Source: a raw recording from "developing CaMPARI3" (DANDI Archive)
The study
CaMPARI is a fluorescent calcium sensor that violet light converts permanently from green to red while calcium is high. Its fluorescence also dims reversibly on binding calcium. The authors expressed CaMPARI1 and candidate variants in mice with viral vectors and compared them by two-photon imaging of living visual cortex.

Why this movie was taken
It is one of many recordings made to compare variants. Mouse phpV14-3 (P60) received variant 14 by retro-orbital injection of a PHP.N-capsid virus. It was imaged at 950 nm, 80 µm deep by the recording's name, during visual stimulation of unstored type and timing. Left: fluorescence; active neurons should get darker, opposite to GCaMP. Right: same area, fall below each pixel's 85th percentile in this clip, in units of estimated noise; dimming is white. Motion, bleaching, stray light or vessel shadows can also show; faint flickering mottle is noise. No motion or bleaching correction is stated. The clip covers 59.6 s in 150 frames, 0.4 s apart, 12 raw frames averaged in each, with smoothing in time and space. It is a crop and excerpt of a longer recording (raw frames 5510-7309 of 9640), chosen using the authors' traces, not at random. No scale; orientation uncertain.

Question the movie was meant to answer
Does this variant's fluorescence change over time in visual cortex during visual stimulation, and if so where, when and how reversibly?

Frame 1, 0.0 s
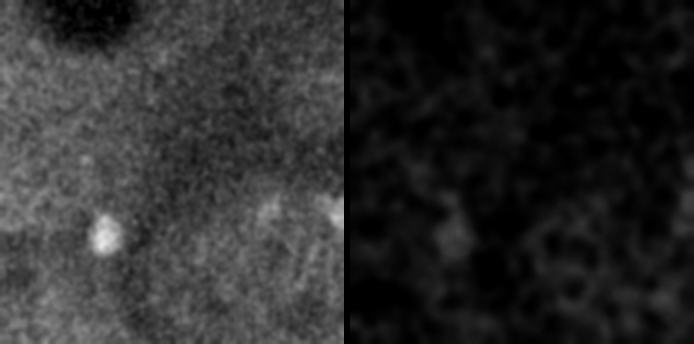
This is living mouse visual cortex at a nominal 80 µm, probably layer 1 or its border with layer 2. In mouse cortex generally, this depth holds mostly apical dendrite tufts and incoming axons, with few cell bodies. That fits the frame: one compact, strongly labelled soma, a second at the crop's edge and a fainter possible one near it stand out from diffuse neuropil fluorescence, crossed by a few thin streaks that may be processes. The round, label-free gap is probably a blood vessel, and the broad dim band may be the shadow of a vessel above.

When neurons fire, calcium enters through voltage-gated channels and binds the sensor's calmodulin, which grips its partner peptide and dims the fluorescent protein. Pumps then clear the calcium and brightness should return. The experiment asks whether visually driven activity produces such reversible dips with variant 14. Permanent conversion needs violet light, and none is described here.

The tissue is already partly dimmed. The bright soma and the edge cell both sit about 15% below their own upper brightness, and the neuropil about 6–8% below. Similar deficits in two cells over a broad neuropil deficit suggest something shared, either widespread calcium or a small change of focus or light. One frame cannot tell which.

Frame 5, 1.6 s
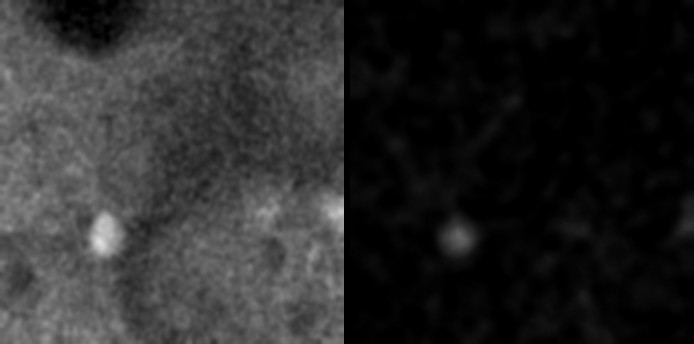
The two labelled cells and the neuropil share the start of this dip, but the bright neuron holds it longest. Its deficit deepens to 0.8 s, when soma and edge cell both bottom out, and has started to shrink by 1.6 s. Neuropil and edge cell brighten sooner, so that by 1.6 s the deficit is concentrated in the bright soma.

If this is calcium, a broad rise in axons and dendrites may have carried both cells along, with the bright neuron firing more or clearing calcium more slowly. The common timing also leaves room for a small focus shift or loss of light at the start. The slower return of one soma is harder to explain that way. The deficit fills the cell body rather than forming a one-sided crescent, so sideways drift is unlikely. The change remains modest, and the soma is still bright. A very faint oblique streak away from the soma could be a process, but is near noise.

Small round dim areas now stand out in the neuropil; they may be unlabelled cell bodies or capillaries.

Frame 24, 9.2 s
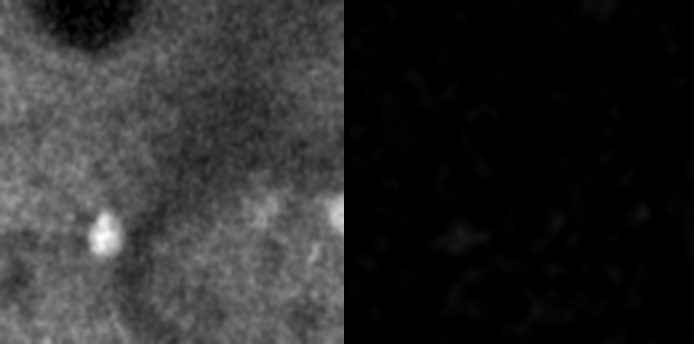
The bright neuron recovers from its first dip: its deficit shrinks by 2.8 s and is smallest at about 4.4 s, when the edge cell and neuropil are bright too. If the dip was calcium, firing probably slowed, letting pumps and exchangers clear calcium so that the sensor's calmodulin released its partner peptide and fluorescence returned. Recovery over about 3.5 s from the minimum argues against permanent bleaching or conversion as the main cause.

A second, weaker dip then builds, deepest at 7.6 s and largely past by 9.2 s. It is not specific to this neuron. Soma and edge cell each lose about 11% of their brightness, reaching their minimum together, and the neuropil loses roughly 4–6%. Shared synaptic input raising calcium in many processes could do this. A small axial shift of the tissue could too: a thin process at the soma's tapered end, distinct while the tissue is bright near 4 s, weakens during the dip. Sideways movement is negligible.

Without stimulus timing, neither dip can be called visually driven.

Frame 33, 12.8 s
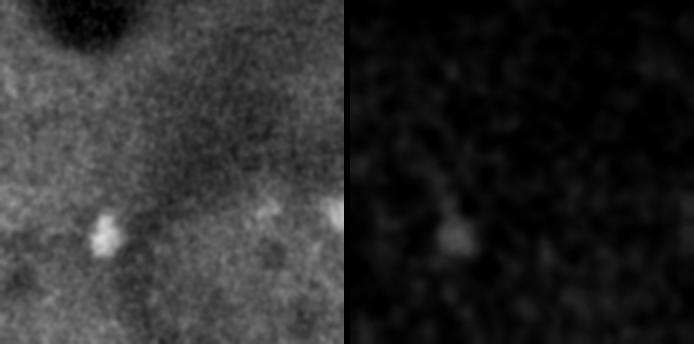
The bright neuron first returns close to its upper brightness, then begins a new dip. Its deficit is small from 10.4 to 11.6 s, just visible at 12.0 s, and clearly fills the soma at 12.8 s. This third return of dimming, after a near-complete recovery, supports a reversible process. If it is calcium, a fresh bout of firing has probably begun, with entry outpacing clearance.

This dip is not confined to one cell. Weak, patchy deficit appears across the neuropil at the same time, the edge cell dims too, and a faint oblique trail runs from the soma. The trail could be a dendrite sharing the calcium rise, while shared synaptic drive could explain the wider dimming. A change of focus or overall brightness could produce both.

Focus evidence is mixed. The thin process beside the soma sharpens around 10.4–11.2 s and then fades as the dip begins. A plane shift would do that, but so would calcium rising in the process itself.

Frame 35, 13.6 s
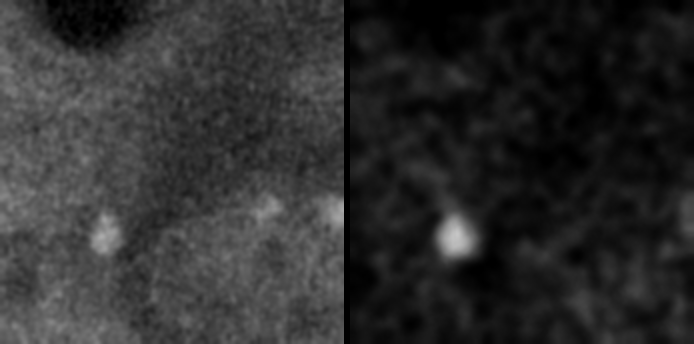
The bright neuron is now probably in its strongest calcium rise so far. The deficit that began around 12.8 s deepens at 13.2 s and again at 13.6 s, and the soma is visibly dimmer, about 27% below its brightness at 10.8 s. This steady climb suggests that repeated firing is bringing in calcium faster than pumps remove it, so more sensor molecules shift into their dim, calcium-bound state.

The soma keeps its place and outline while dimming throughout, which favours calcium over sideways drift. The thin trail stays attached to the tapered end, as a dendrite would.

The neuron is not dimming alone. The edge cell is about 16% below its earlier brightness and the neuropil 8–9%, both falling in step with it. Much shared synaptic input, raising calcium in many axons and dendrites, could explain this. Loss of light alone could not, because the fainter possible cell loses only about 4%. A small focus change could still add to the shared part.

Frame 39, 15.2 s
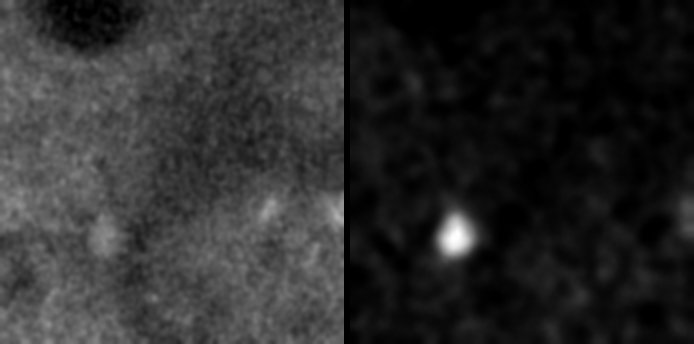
The bright neuron drives its probable calcium rise higher and then holds it. Its deficit climbs until about 14.4 s and stays near that level through 15.2 s, with fluorescence about 35% below its earlier bright level at the 14.8 s minimum. A plateau could mean continued firing with entry and clearance balanced, or calcium staying on a slowly releasing or nearly saturated sensor. The fluorescence itself flattens, so the display's upper limit is not the cause.

The soma now separates from its surroundings in time. The neuropil is dimmest at 14.0 s, about 10% down, and is brightening by 14.8 s. The edge cell reaches its own minimum at 14.4 s, about 21% down, and is clearly recovering by 15.2 s. The bright soma is still dim. A broad event with a longer calcium rise in one neuron would look like this. The fainter possible cell loses only about 4%, so shared loss of light cannot explain the main event, though a focus shift could add to it.

The trail at the tapered end fades along with the neuropil's deficit, so it may belong to the shared dip rather than to this cell's longer one.

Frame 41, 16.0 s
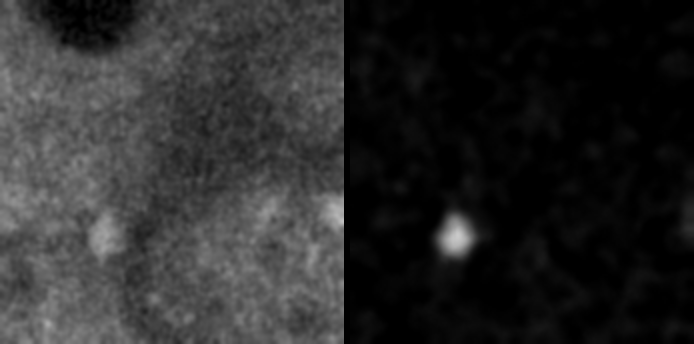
The bright neuron is starting to come down from its probable calcium peak. Its deficit eases at 15.6 s and again at 16.0 s, and the soma regains some brightness, ending the plateau. Firing has probably slowed or stopped, so pumps and exchangers now outpace calcium entry, and some sensor molecules release calcium and return to their bright state. Only about a fifth of the lost brightness is back. Continued weak firing, slow calcium clearance or slow release by the sensor could each explain this; slow calcium unbinding is a known property of the parent sensor, CaMPARI1 (PMC6202339), though variant 14 may differ.

The edge cell has regained nearly half of its loss and the neuropil more than half, so the shared dip is ending well ahead of this neuron's own. The deficit shrinks across the whole soma without moving, as expected if calcium falls throughout the cell. Focus may also be shifting slightly: the fainter possible cell becomes broader and less distinct, while a round dim area in the neuropil sharpens. Part of the soma's brightening could therefore be optical.

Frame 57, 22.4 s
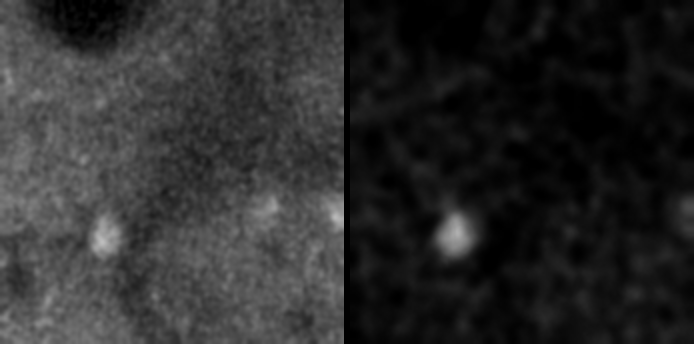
The bright neuron probably clears much of its calcium, then begins another rise. Its deficit falls steadily to 18.8 s, when about 70% of the lost brightness has returned, and the soma stays in place. The edge cell and neuropil are fully bright by then. The deficit that remains belongs to this neuron alone, as expected if its calcium, or calcium held by the sensor, has not yet cleared. Residual firing is possible too.

The recovery does not slow to a halt: it reverses. The deficit grows slightly from 19.2 to 20.0 s, levels off to about 21 s, then climbs to 22.4 s. Renewed firing is plausible, but this dip is again shared: the edge cell falls about 16% from its 18.8 s brightness, and deficit spreads through the neuropil, partly as faint streaks. Shared synaptic input could do this, but so could an axial shift. The fainter possible cell becomes compact again at 22.4 s, as at 15.2 s, while a thin process near the edge cell fades.

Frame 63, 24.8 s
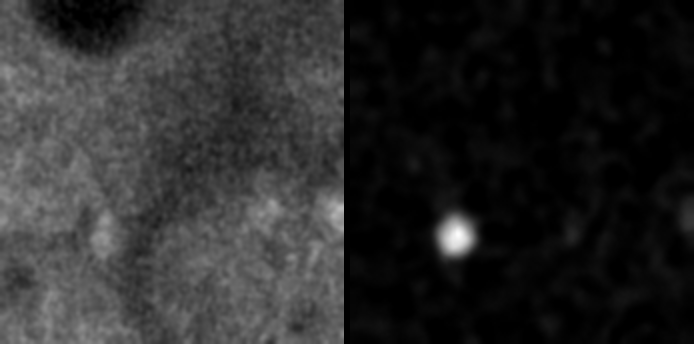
The bright neuron probably fires a second strong bout, and calcium is already starting to fall. Its deficit climbs steeply from 22.4 to 23.6 s, peaks around 23.6–24.0 s when the soma nearly blends into the neuropil, then eases through 24.8 s as some brightness returns. Calcium entry probably outpaced clearance for just over a second, then dropped as firing slowed, letting pumps and exchangers free some sensor from its dim, calcium-bound state.

The event again has two parts. The neuropil is dimmest at 23.2 s, about 8–9% below its 18.8 s level, and the edge cell at 23.6 s, about 19% below. Both then brighten while the soma is still near its minimum, about 30% below that level. A stub of deficit at the soma's tapered end follows the neuropil's timing. It could be a thin dendrite clearing calcium sooner, but nothing separates it from its surroundings. The fainter possible cell dims by only a few percent, so uniform light loss does not explain the event.

Round dim areas sharpen by 24.4–24.8 s, so a focus shift may contribute to the recovery.

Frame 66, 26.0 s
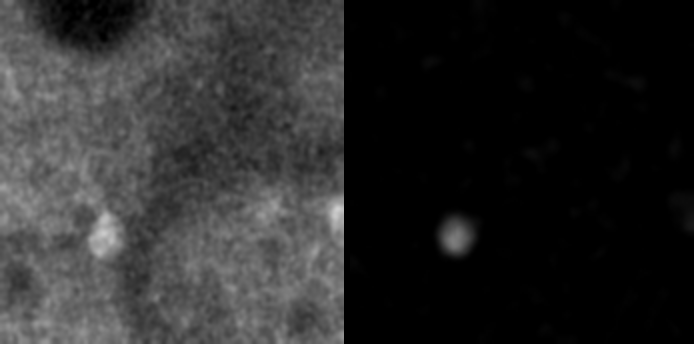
The bright neuron is clearing its second large probable calcium load. Its deficit falls at every step from 24.8 to 26.0 s, to just over half of its peak, and the soma again stands out from the neuropil. Firing has probably dropped, so pumps and exchangers remove calcium and the sensor's calmodulin lets go of its partner peptide, restoring fluorescence. The fall has not begun to slow, and the remaining deficit shows that recovery is incomplete. A gradual return over seconds resembles that after the first large event, which supports a reversible sensor response over bleaching; it cannot separate slow calcium clearance from slow sensor release.

This is one of the clearest moments of single-cell dimming. By 26.0 s the neuropil is fully back at its bright level and the edge cell is close to its own, yet the soma is still about 22% below its upper brightness. A loss of light over the whole field cannot do that, and a focus shift would have to affect one cell almost alone. The fainter possible cell becomes more diffuse as the neuron brightens, so slight focus change may still tint the recovery.

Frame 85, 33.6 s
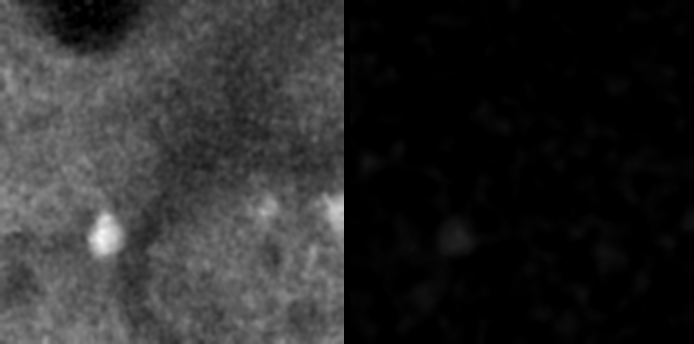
The bright neuron dims again before it finishes clearing its second large probable calcium load. From 26.4 to 27.6 s its fluorescence falls about 8%, so this is a renewed dip, not just a pause. It recovers by 29.2 s, then nearly stalls until 31.6 s before rising again to 32.8 s, when it levels off. A further small bout of calcium entry could explain the dip, and continued weak firing the stall.

The renewed dip is partly shared. The neuropil loses about 4% with the same timing, but the edge cell only about 2%. A stub of deficit at the soma's tapered end appears with it, and a faint, curved trail accompanies the stall. Both could be dendrite, though the stub follows the neuropil too.

By 33.6 s about three quarters of the brightness lost in the second event has returned, and the soma is still about 9% below its upper level. Such recovery nearly ten seconds after the peak supports reversible dimming by the sensor, not bleaching. The fainter possible cell is compact at 33.6 s while the neuron is bright, weakening my earlier link between that focus state and dimming.

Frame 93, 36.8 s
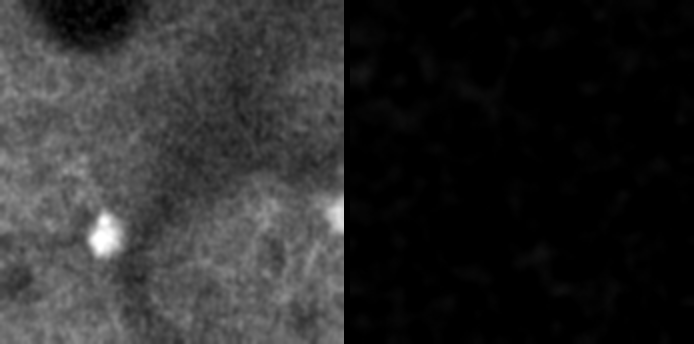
The bright neuron now probably reaches its lowest calcium so far after the second large event. The last trace of deficit in its soma fades between 34.0 and 35.2 s and stays absent through 36.8 s, while fluorescence keeps rising to about 35.6 s and then holds. With little new calcium entry, pumps and exchangers have probably returned calcium to rest and most of the sensor to its bright state. Full recovery after two deep dips is strong evidence against lasting bleaching or conversion.

Some of this final brightening may be optical. As the soma brightens, the fainter possible cell becomes diffuse, a thin process appears in distant neuropil from 34.8 to 35.6 s, and by 36.4 s a rounded knob is resolved at the soma's tapered end, as expected if the plane shifts slightly. The knob could be the base of a dendrite.

At 36.8 s, weak branching deficit in the neuropil spares the soma and is close to noise, so I do not read it as activity.

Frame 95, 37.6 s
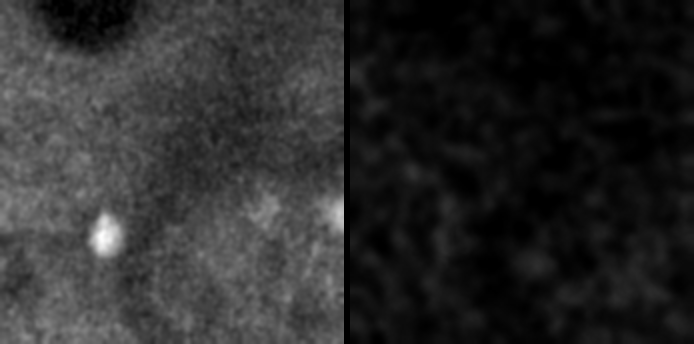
The cortex shows a shared dimming here that is not led by the bright neuron. From 36.8 to 37.6 s, deficit spreads as fine mottle through most of the neuropil, which loses about 5–7% of its brightness. The edge cell loses about 11% and the bright neuron about 8%. The neuron's soma does not stand out from this background of deficit, so there is no clear sign that it has begun a third large calcium rise. The neuropil's own dip is already well over half as deep as in the first large event, so a broad dip of this kind can occur without a large response in this soma.

Many axons and dendrites responding together to common synaptic input could dim the sensor this broadly; in layer 2/3 of mouse visual cortex, neuropil calcium is modulated more reliably by moving gratings than neighbouring somata (PMC5519560). Movement of the tissue along the optical axis is also possible: the thin process near the edge cell fades, the knob on the soma blends into it, and the fainter possible cell becomes more distinct. A small loss of light could add to this. The most noticeable patch of deficit lies in neuropil with no resolved cell, so I would not assign it to a neuron.

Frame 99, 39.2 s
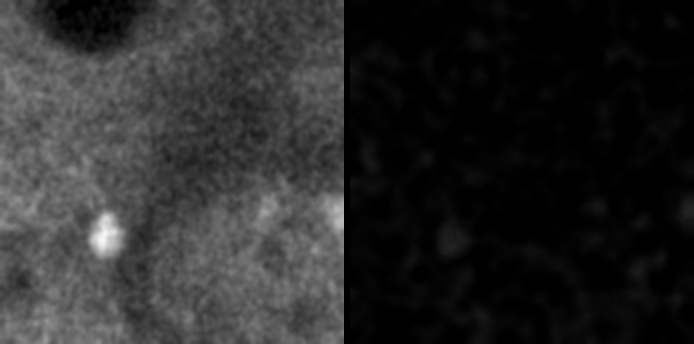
The shared dimming lifts from the neuropil first and from the two labelled cells later. The neuropil is dimmest at 38.0 s and its mottle then fades to 39.2 s. The soma's deficit fills the cell body and peaks at 38.4 s, eases slightly at 38.8 s and more by 39.2 s. It is far smaller than in the two large events, so at most a little firing has shifted a small fraction of the sensor into its dim, calcium-bound state. The edge cell dims at least as much, about 16% below its brightness near 36.4 s, and reaches its minimum at the same moment, so nothing here singles out the bright neuron. Shared input to both cells would fit.

Movement still competes with calcium. At 38.0 s the deficit lies along one flank of the soma, as a slight displacement would produce, before becoming more even. The knob at the tapered end and the round dim areas then sharpen, suggesting the plane shifts back. However, the soma had no deficit when the knob was resolved near 36.4 s, and the delay of both cells behind the neuropil is not what one common shift would give.

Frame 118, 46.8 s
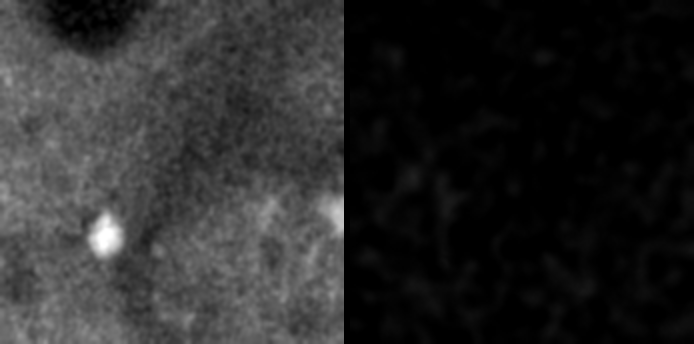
The bright neuron probably returns to rest, with no third large calcium rise. Its deficit is gone by about 40.4 s, and it brightens to the top of the display by 43.2–44.4 s, as expected if pumps and exchangers hold calcium low and most of the sensor is in its bright state. The edge cell reaches its highest brightness of the clip so far and the neuropil loses nearly all its deficit, so part of this brightening is shared, through quieter tissue or better focus.

At 43.2–44.4 s a thin, bent process runs from the soma's tapered end into the neuropil, which supports the dendrite reading.

Between 44.4 and 46.0 s a shared dip follows. The edge cell loses about 15% and the neuropil 6–8%, while the dendrite-like process disappears. The bright soma seems spared, but it had been above both the display's limit and its reference level, which hides a fall; its unclipped rim dims by about as much as the edge cell. By 46.8 s the dip is lifting, leaving a faint streak along one flank of the soma. Shared synaptic input could explain it, but loss of the process from view fits an axial shift at least as well.

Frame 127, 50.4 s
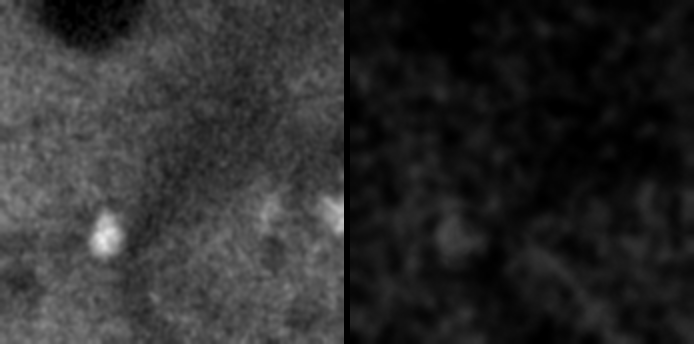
The cortex first settles into one of its quietest stretches, then dims broadly. Deficit fades almost everywhere by 48.8 to 49.6 s while the bright neuron and edge cell stay bright, so calcium is probably near rest and most of the sensor calcium-free. The thin process reappears at the neuron's tapered end from 48.0 to 49.6 s. Its return at the same place strengthens the dendrite reading.

By 50.4 s, within 0.8 s, weak deficit spreads through the neuropil and fills the bright neuron's soma, slightly more strongly there but far below the two large events. A small calcium rise within shared synaptic activity could explain this. A plane shift is at least as likely: the dendrite-like process disappears, the process near the edge cell nearly vanishes, and the edge cell dims and changes outline, which calcium alone would not cause. An oblique streak of deficit crosses neuropil far from the soma, perhaps another process leaving focus. Whether the soma's dip deepens on its own would help separate the two.

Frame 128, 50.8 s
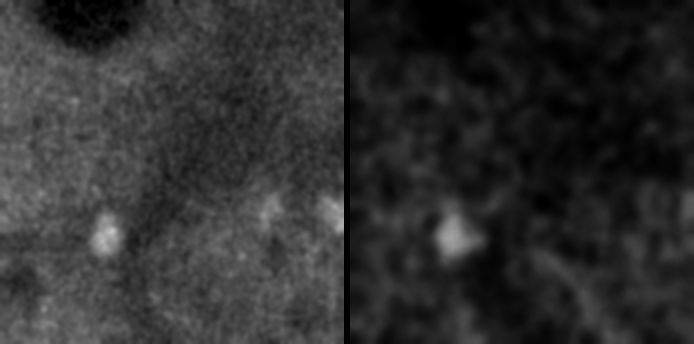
The bright neuron probably begins a third large calcium rise. Within 0.4 s its deficit jumps from a little above the neuropil to far above it, and the soma visibly dims in place. This answers the test I set at 50.4 s: the soma's dip does deepen on its own, so a shared dimming or plane shift can no longer explain most of it. A burst of firing has probably opened voltage-gated calcium channels faster than pumps can compensate, moving much more sensor into its dim, calcium-bound state.

The shared dip deepens at the same time. The neuropil is now dimmer than at any earlier point in the clip, about 9–11% below its brightness a second and a half before, and the edge cell has lost about 21%, against at least 28% in the soma. Strong common input may therefore be driving this neuron along with its surroundings. The fainter possible cell loses about 8–9%, so some light loss or focus shift could contribute. A deficit extends into the tapered end, where the dendrite-like process was seen, although loss of focus could also darken it. Far from the soma, the oblique streak becomes a clearer, curved line, perhaps an active neurite or one leaving focus.

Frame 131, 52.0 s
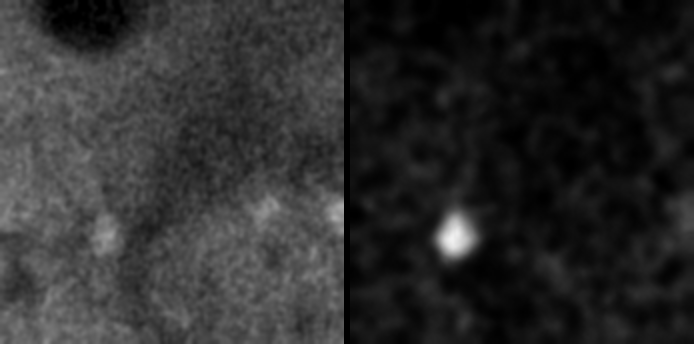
The bright neuron probably drives its third large calcium rise to a peak within about a second. Its deficit jumps again by 51.2 s, climbs less to a maximum at 51.6 s and eases only slightly by 52.0 s, while the soma dims close to neuropil level, at least 37% below its brightness near 49.2 s. Calcium entry probably outpaced clearance in a brief burst, then came close to balancing it. The sensor nearing saturation could also flatten the top.

The shared part peaks first. Neuropil and edge cell are both dimmest at 51.2 s, the edge cell about 24% and the neuropil 9–11% down, the deepest broad dip of the clip so far. By 52.0 s they are recovering, though both are still clearly dim, while the soma has barely begun. The fainter possible cell falls less than the edge cell, so uniform light loss cannot explain the event. The deficit's early bulge on one flank shrinks into the soma, suggesting that slight displacement added to its onset.

The stub at the tapered end fades with the neuropil, as in the earlier large events; faster clearance in a thin dendrite or returning focus could do this. The distant curved line fades too, so I now doubt it was an active neurite of this cell.

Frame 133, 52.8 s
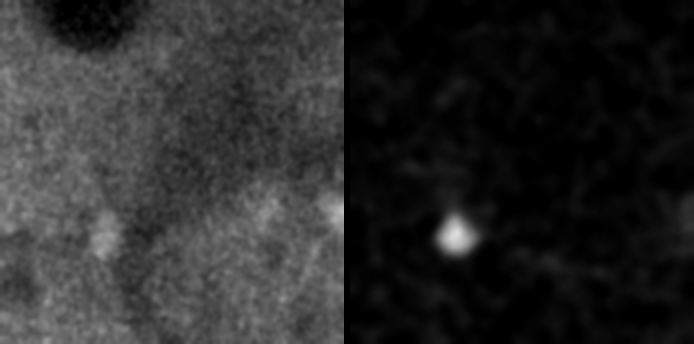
The bright neuron is starting to leave its third probable calcium peak, but slowly. Its deficit eases a little at 52.4 s and again at 52.8 s, while the soma regains only slight brightness. Firing has probably slackened enough for pumps and exchangers to edge ahead of calcium entry. Continued weak firing, or slow calcium release by a heavily loaded sensor, could hold back the return.

The surroundings recover faster. By 52.8 s the neuropil has regained roughly half or more of its loss and the edge cell nearly a third, against less than a tenth for the soma. Neither is yet back at rest: the neuropil is still about 4% below its quiet level and the edge cell about 17%. This supports two overlapping components: a brief, broad one, from shared input or movement, and a longer calcium rise in one neuron.

Focus is probably shifting again: the thin process near the edge cell sharpens into a long line as the fainter possible cell becomes diffuse. Part of the soma's small brightening could therefore be optical.

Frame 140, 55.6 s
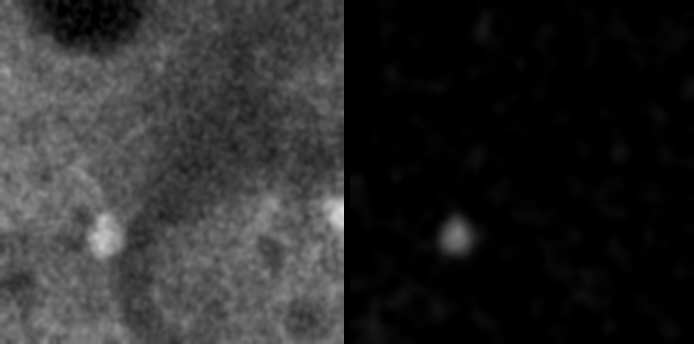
The bright neuron clears part of its third probable calcium load, but not in one smooth fall. Its deficit eases through 53.6 s, climbs again by 54.4 s, then falls at each step to a little over half of the earlier peak by 55.6 s, while the soma brightens in place. A brief renewed burst of firing could have interrupted clearance before pumps and exchangers regained the lead and freed sensor from its dim, calcium-bound state.

The rebound is not this cell's own. The neuropil and the edge cell each dim again by about 2–3%, with their minimum at 54.4 s like the soma's roughly 4%, so shared input, movement or a small light loss could account for it.

The final recovery may also be partly optical: by 55.6 s the dendrite-like process reappears at the tapered end and round dim areas sharpen, while the process near the edge cell fades. By then the edge cell and neuropil are almost back to rest. The remaining deficit, now almost confined to the soma, suggests calcium there is still above rest.

